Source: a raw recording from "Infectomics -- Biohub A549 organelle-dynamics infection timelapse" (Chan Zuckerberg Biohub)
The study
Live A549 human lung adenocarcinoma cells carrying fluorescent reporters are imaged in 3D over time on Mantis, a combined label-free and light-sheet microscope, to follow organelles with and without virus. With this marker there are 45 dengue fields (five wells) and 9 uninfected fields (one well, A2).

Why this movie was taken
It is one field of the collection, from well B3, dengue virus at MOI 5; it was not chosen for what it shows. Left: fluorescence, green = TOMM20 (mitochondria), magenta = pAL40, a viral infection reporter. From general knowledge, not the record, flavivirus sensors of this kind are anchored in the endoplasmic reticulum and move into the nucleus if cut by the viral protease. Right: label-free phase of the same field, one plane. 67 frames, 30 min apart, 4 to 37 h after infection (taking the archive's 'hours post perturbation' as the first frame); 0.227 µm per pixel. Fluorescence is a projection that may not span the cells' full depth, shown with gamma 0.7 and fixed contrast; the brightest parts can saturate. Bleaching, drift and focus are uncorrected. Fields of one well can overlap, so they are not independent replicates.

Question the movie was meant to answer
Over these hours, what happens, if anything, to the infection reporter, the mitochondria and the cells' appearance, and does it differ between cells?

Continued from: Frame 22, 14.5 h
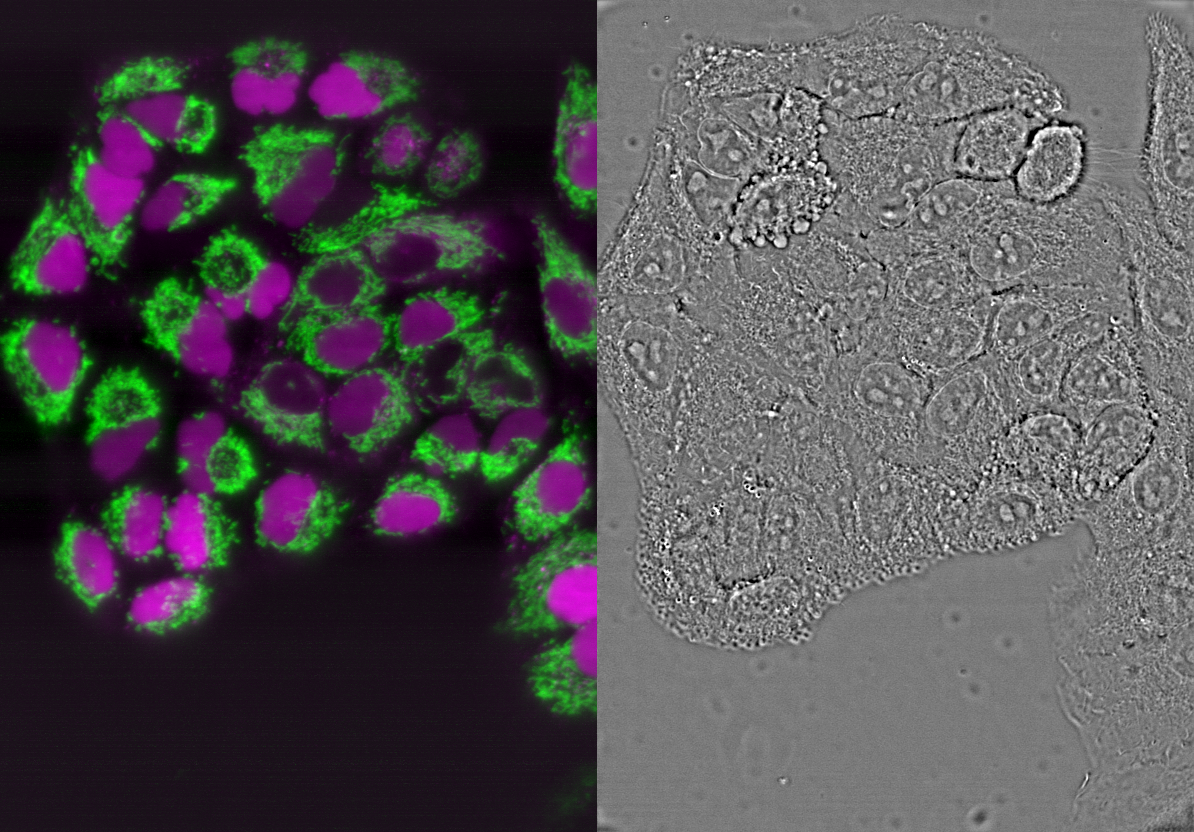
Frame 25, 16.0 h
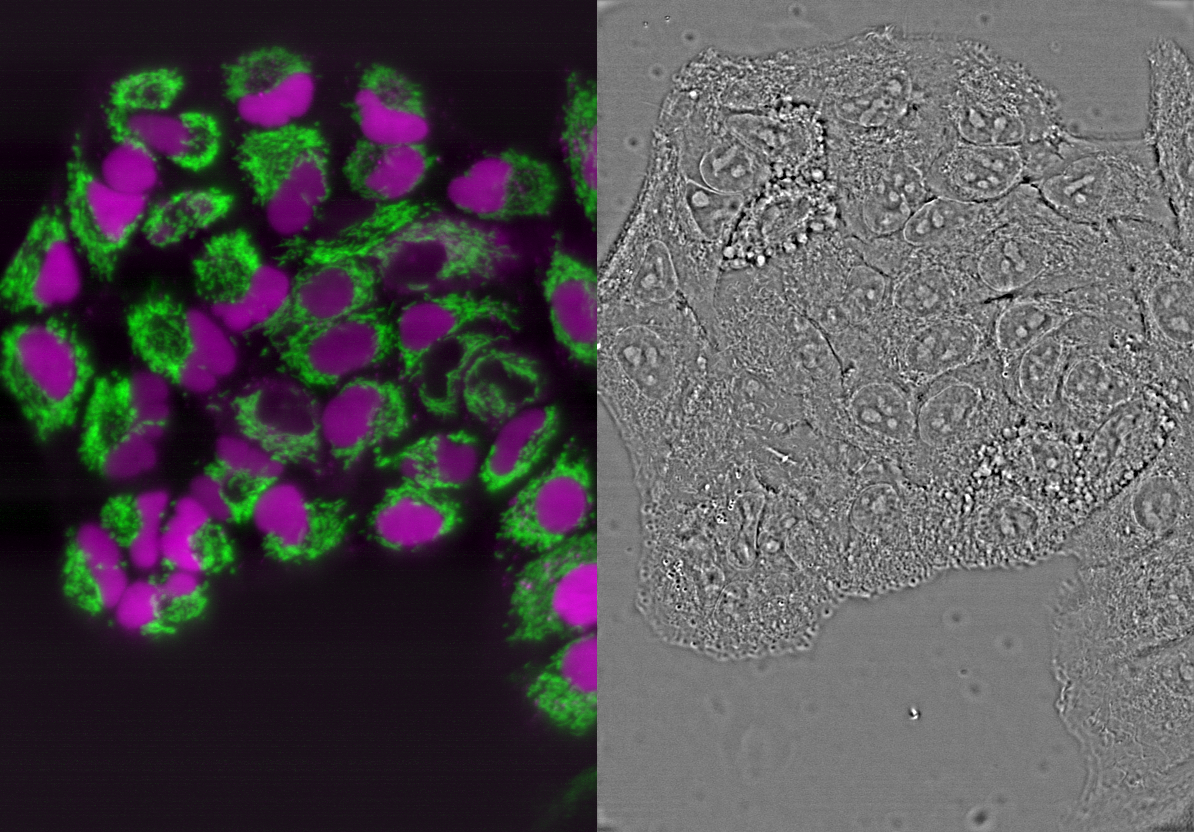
Division pauses across the island, and the cells that just divided re-spread. Both upper-right daughters have refilled their nuclei with pAL40 by 15.5 h and lie flat, so even the one that lagged at 14.5 h completes import. No new cell rounds up.

Nuclear lobing now looks less like brief early-G1 reshaping. In several bright cells, the nuclei stay indented or kidney-shaped against a compact TOMM20 mass, and mitochondrial strands thread into the clefts. Dengue can build dense perinuclear convoluted membranes [PMC8540793], which might crowd mitochondria and press on the nucleus; incomplete post-mitotic reshaping remains possible. Dim central cells instead keep oval nuclei and looser threads, so the cells differ in architecture as well as reporter.

The persistently blebbing upper-left cell stays attached, but mitochondria spread over its nucleus, where pAL40 becomes less distinct; this may be overlap rather than export. Refractile blebs or vesicles increase around the two lower-right daughters born at 10.0 h from the vesicle-ringed cell. Their smoother surfaces since 11.5 h give way again without mitochondrial collapse, so blebbing recurs in this lineage and does not by itself mean death.

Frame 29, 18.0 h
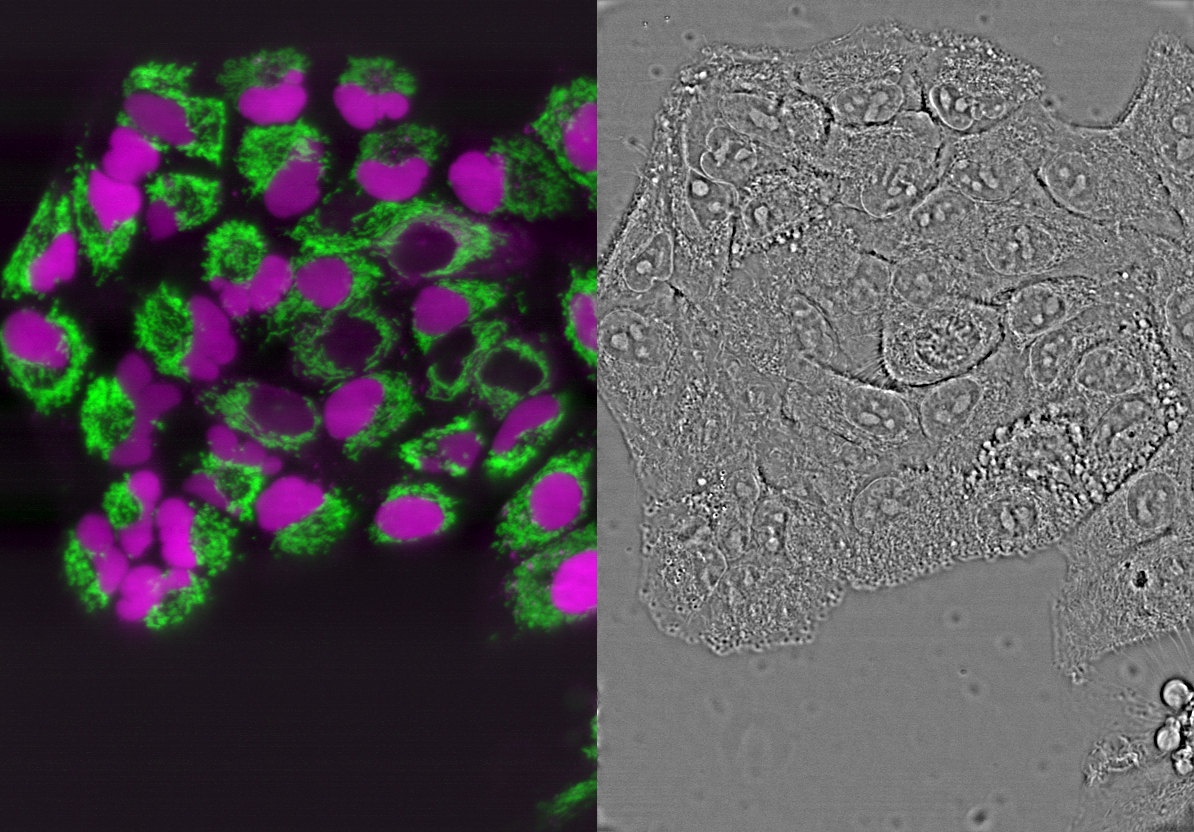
The cells keep reshaping their interphase nuclei while one re-enters mitosis. A central cell with a moderately filled nucleus releases pAL40 between 17.5 and 18.0 h as its margins draw in, probably at envelope breakdown. In the inner upper-right cell, the nucleus shifts from oval to kidney-shaped by 17.5 h beneath a compact TOMM20 mass; lobes deepen in the central-left cells too. This happens without a new division, so incomplete post-mitotic reshaping fits less well. Crowding by perinuclear membranes or centrosome-organised forces could be pressing on the nuclei, but no ER marker shows this.

The upper-left blebbing cell largely smooths out, and its nucleus re-emerges with reporter from 17.0 h, supporting overlap over export. Its stress was reversible; the lower-right pair still blebs. Dim central cells keep loose mitochondrial threads.

At the lower-right border, one spread cell abruptly retracts by 18.0 h, leaving fibres and small refractile spheres. Death or blebbing mitosis are both possible.

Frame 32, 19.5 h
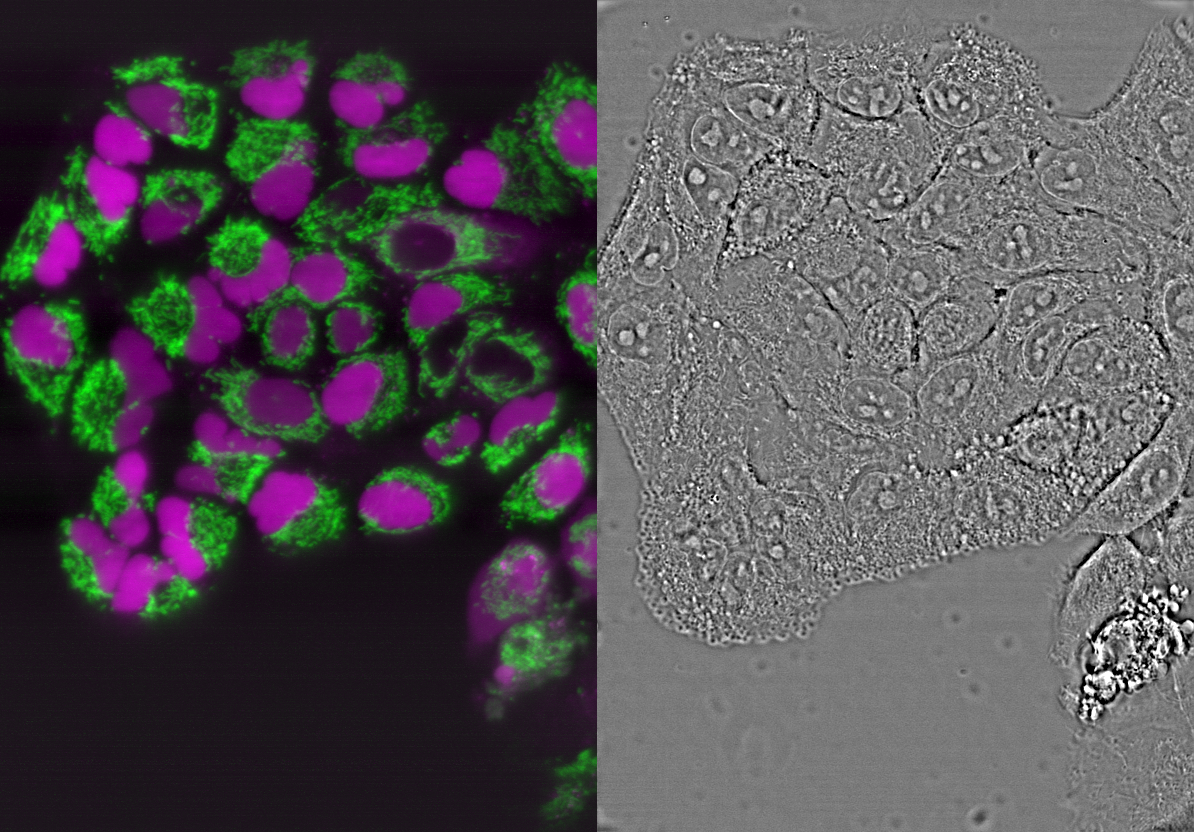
The island now shows both successful division and apparent cell failure. The central cell that released pAL40 rounds into a sphere by 18.5 h, blebs and elongates at 19.0 h, and by 19.5 h is two daughters with modest nuclear reporter, each ringed by re-formed TOMM20 threads.

The retracted lower-right cell keeps blebbing through 19.5 h without re-spreading, its mitochondria clumped and reporter in rounded bodies at its edge. This now favours apoptosis-like death over mitosis, though other blebbing cells recovered and no death marker is present.

Its neighbour keeps a bright nucleus until 18.5 h, then retracts as pAL40 falls in the nucleus and spreads into the cytoplasm. A nuclear outline remains at 19.0 h, so early mitosis or a leaking envelope are both possible.

One of the persistently blebbing pair also contracts around a small nucleus that keeps its reporter, so its stress may be progressing. The two dim central cells remain unchanged; failure is not island-wide.

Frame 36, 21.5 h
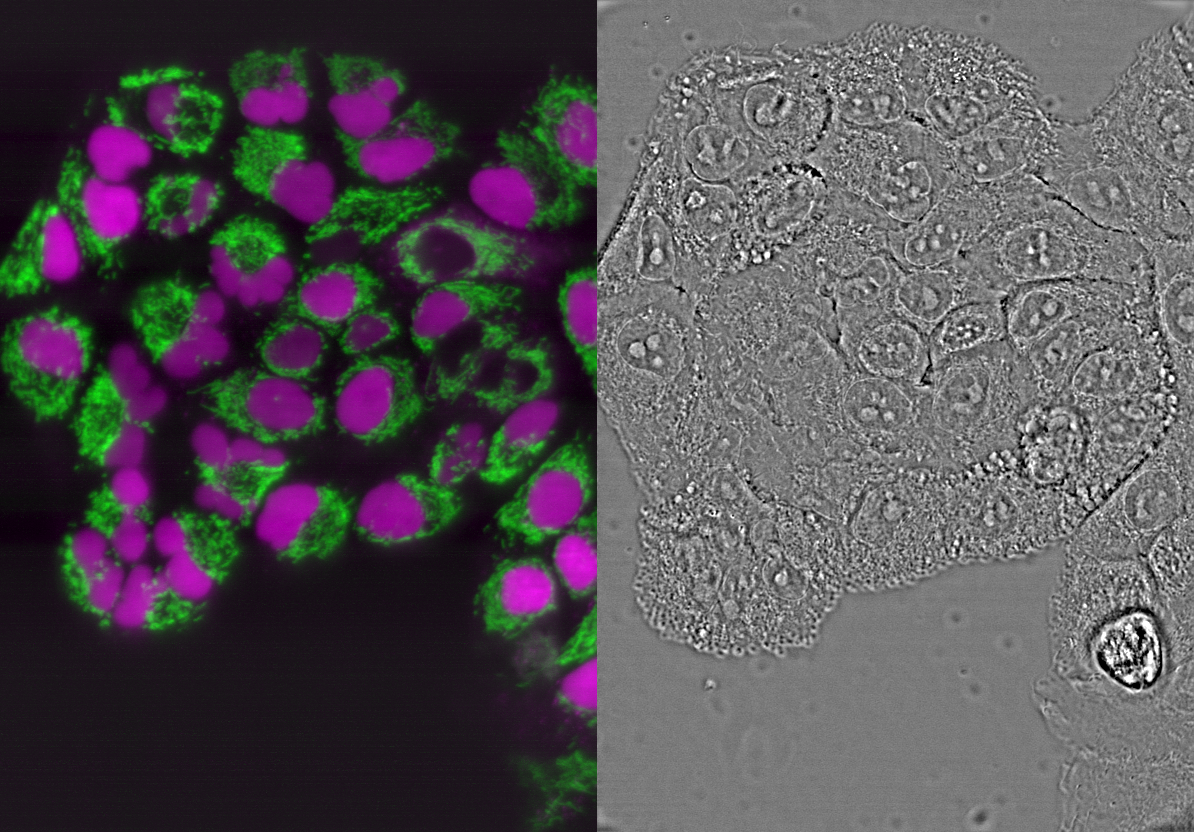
One of the two ambiguous lower-right outcomes is now division, the other looks like death. The neighbour whose nucleus lost pAL40 yields two adjacent cells whose nuclei refill by 20.0 h and that spread with rings of TOMM20 threads by 21.5 h. That corrects the leaking-envelope alternative: it was mitosis. The retracted cell instead compacts into a smooth-edged refractile sphere by 21.0 h while both reporters fade, strengthening the case for death, though a sphere lifting out of the projection would also dim.

The contracted blebbing cell loses distinct nuclear pAL40 by 20.5 h without dividing, and only patchy signal is back by 21.5 h; its mitochondria look sparse and large blebs or vacuoles surround it. Envelope leakage or shape change could explain this. The upper-left cell blebs again as mitochondria cover its nucleus, so its recovery was temporary.

The new central daughters stay only moderately filled. The elongated cell near them keeps pAL40 in its cytoplasm and a dim nucleus, as expected for uncut reporter.

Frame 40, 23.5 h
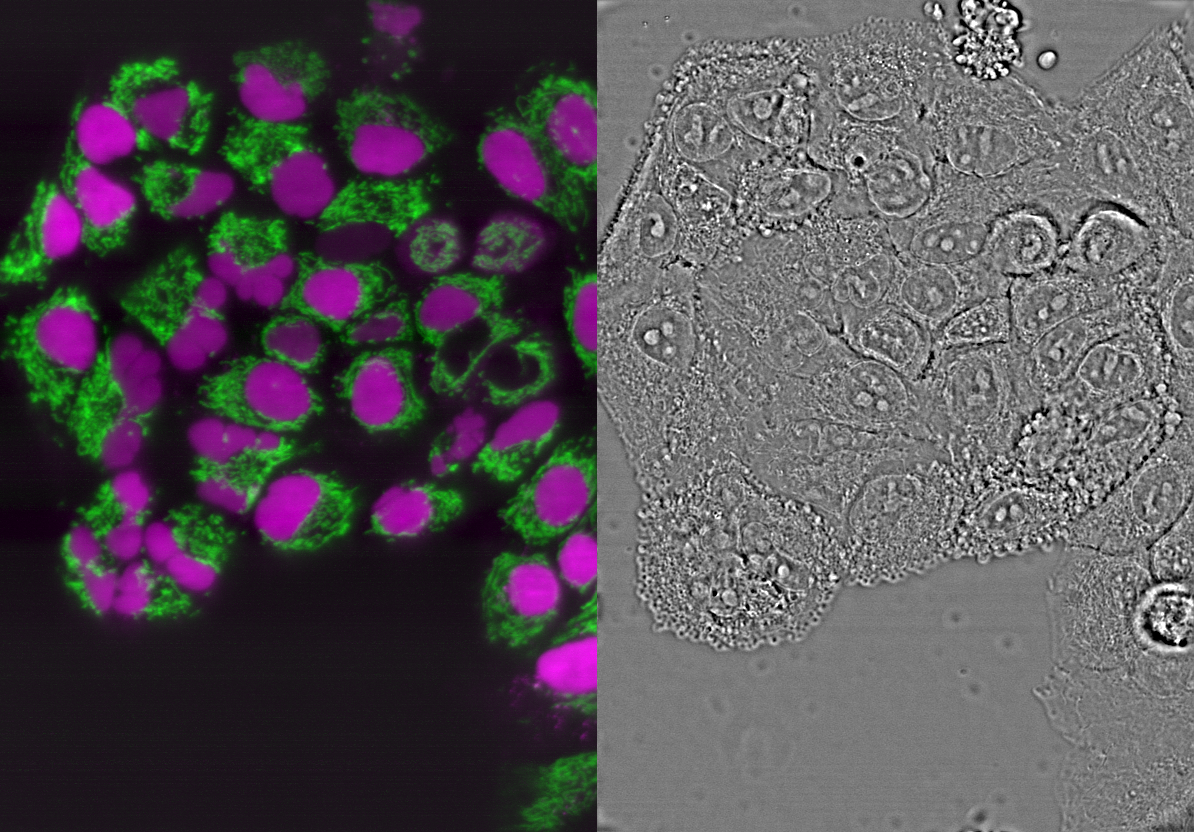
Two cells now show opposite fates. At the upper margin, a cell with a bright, lobed nucleus collapses between 22.0 and 22.5 h into a cluster of blebs. By 23.5 h pAL40 remains in shrunken, irregular bodies and TOMM20 only in scattered puncta. This abrupt blebbing and loss of the mitochondrial network suggest apoptosis, although no caspase or membrane-integrity marker confirms it. Viral stress could have triggered it, but neighbours with equally bright, lobed nuclei survive, so nuclear reporter does not predict immediate death.

The elongated cell with reporter in its cytoplasm and a dim nucleus instead enters mitosis. Its mitochondria close over the nuclear region at 23.0 h, and by 23.5 h two rounded daughters lie side by side, their pAL40 still diffuse. If the reporter is mostly uncut, their re-formed nuclei should stay dim, unlike those of earlier dividers.

In the two upper-left cells, mitochondria draw aside and nuclear reporter reappears, again favouring overlap. The contracted lower-right cell also regains a small, lobed reporter-filled nucleus from 22.0 h, though its mitochondria remain sparse among refractile vesicles, so its collapse was at least partly reversible.

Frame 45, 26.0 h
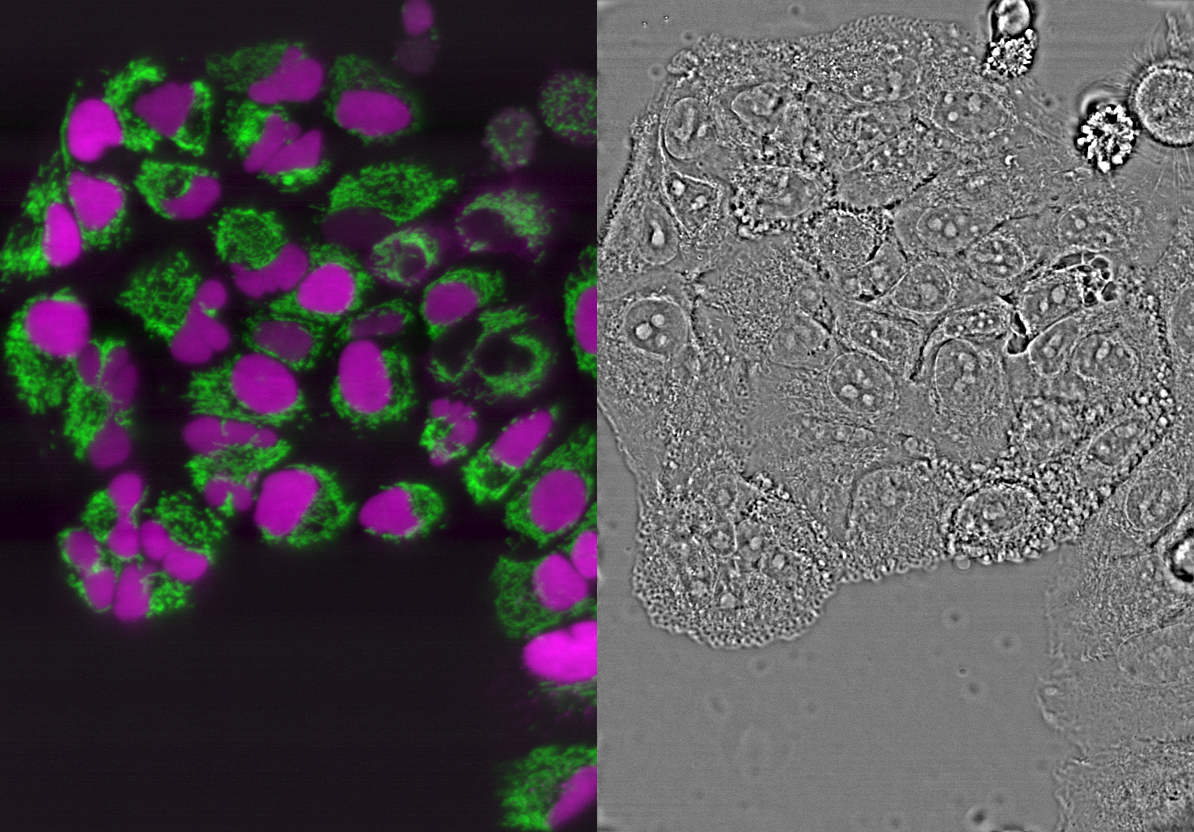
Two divisions now give the internal comparison earlier notes lacked. The elongated cell's daughters re-spread by 26.0 h, but their nuclei stay dim while pAL40 remains cytoplasmic. In contrast, an upper-central cell empties its bright nucleus by 24.5 h and is two daughters at 25.0 h, which refill by 25.5 h. Mitosis therefore does not itself load nuclei. The refilling cells probably hold a cleaved, importable reporter and the others mostly uncut, ER-anchored reporter, although cleavage and infection are not measured directly.

At the upper right, a cell with a bright nucleus collapses between 24.0 and 24.5 h into refractile blebs, leaving faint TOMM20 and little reporter. This is the third apoptosis-like collapse, after those at the lower-right border and the upper margin. Its neighbour, equally bright until 25.0 h, instead becomes a smooth sphere with retraction fibres and dispersed pAL40, probably mitosis. Similar nuclear signal still precedes different fates.

The contracted lower-right cell continues to recover, its lobed nucleus larger and its mitochondria denser as its blebbing eases. The unfilled central cells stay dark with intact networks.

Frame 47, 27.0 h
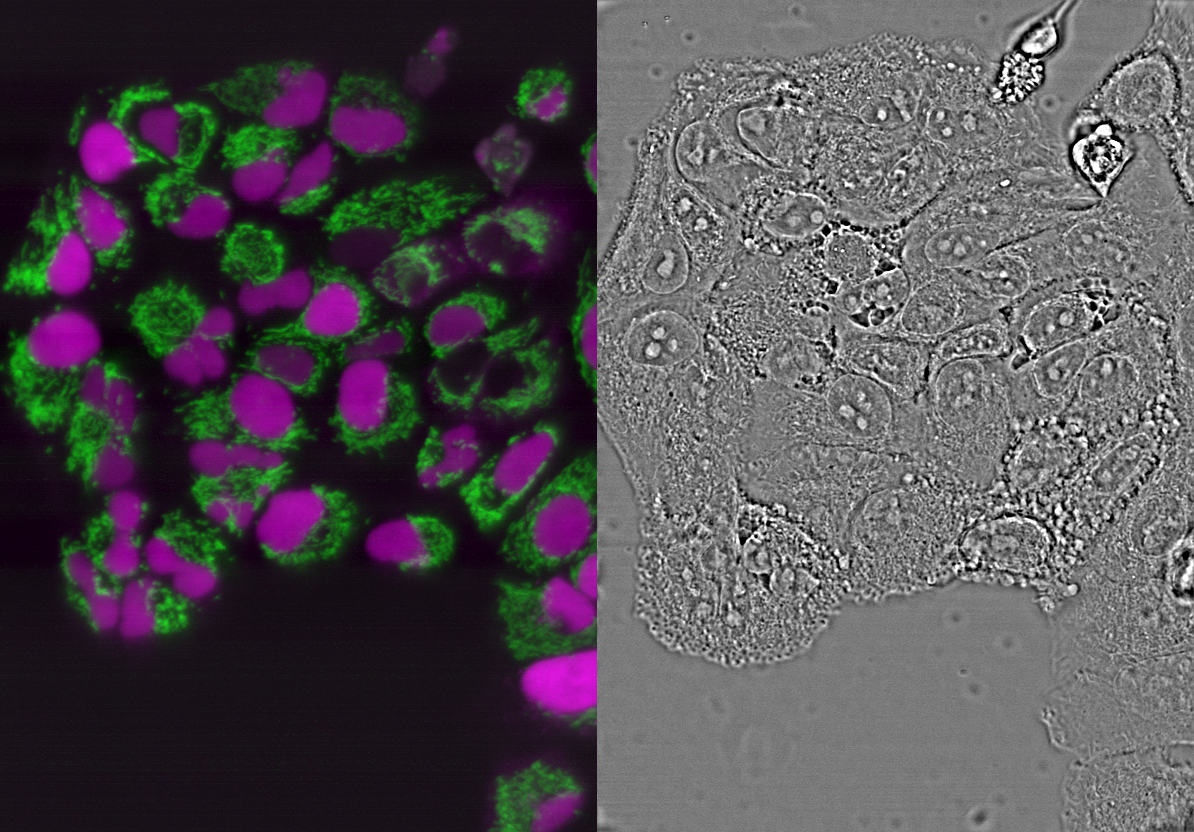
The smooth upper-right sphere was in mitosis, as suspected: by 26.5 h it has relaxed into a spreading cell whose nucleus is refilling with pAL40, and a second filled nucleus appears at the field edge, probably its sister. A lower-right edge cell may repeat this within an hour, doming up with dispersed reporter at 26.5 h, then flattening around a smaller, dimly filled nucleus by 27.0 h. The collapsed cell beside the upper-right divider instead shrinks into a compact, angular remnant with faint TOMM20, supporting death.

In a central-left interphase cell, fanned-out mitochondria draw into a rounded mass against the lobed nucleus by 27.0 h. TOMM20 still marks threads, so this is repositioning, not fragmentation; centrosome-directed transport or perinuclear membrane crowding could drive it. The elongated cell's daughters still exclude reporter from their nuclei, strengthening the contrast with refilling cells. Bleb-like vesicles shift between upper-central cells without mitochondrial collapse.

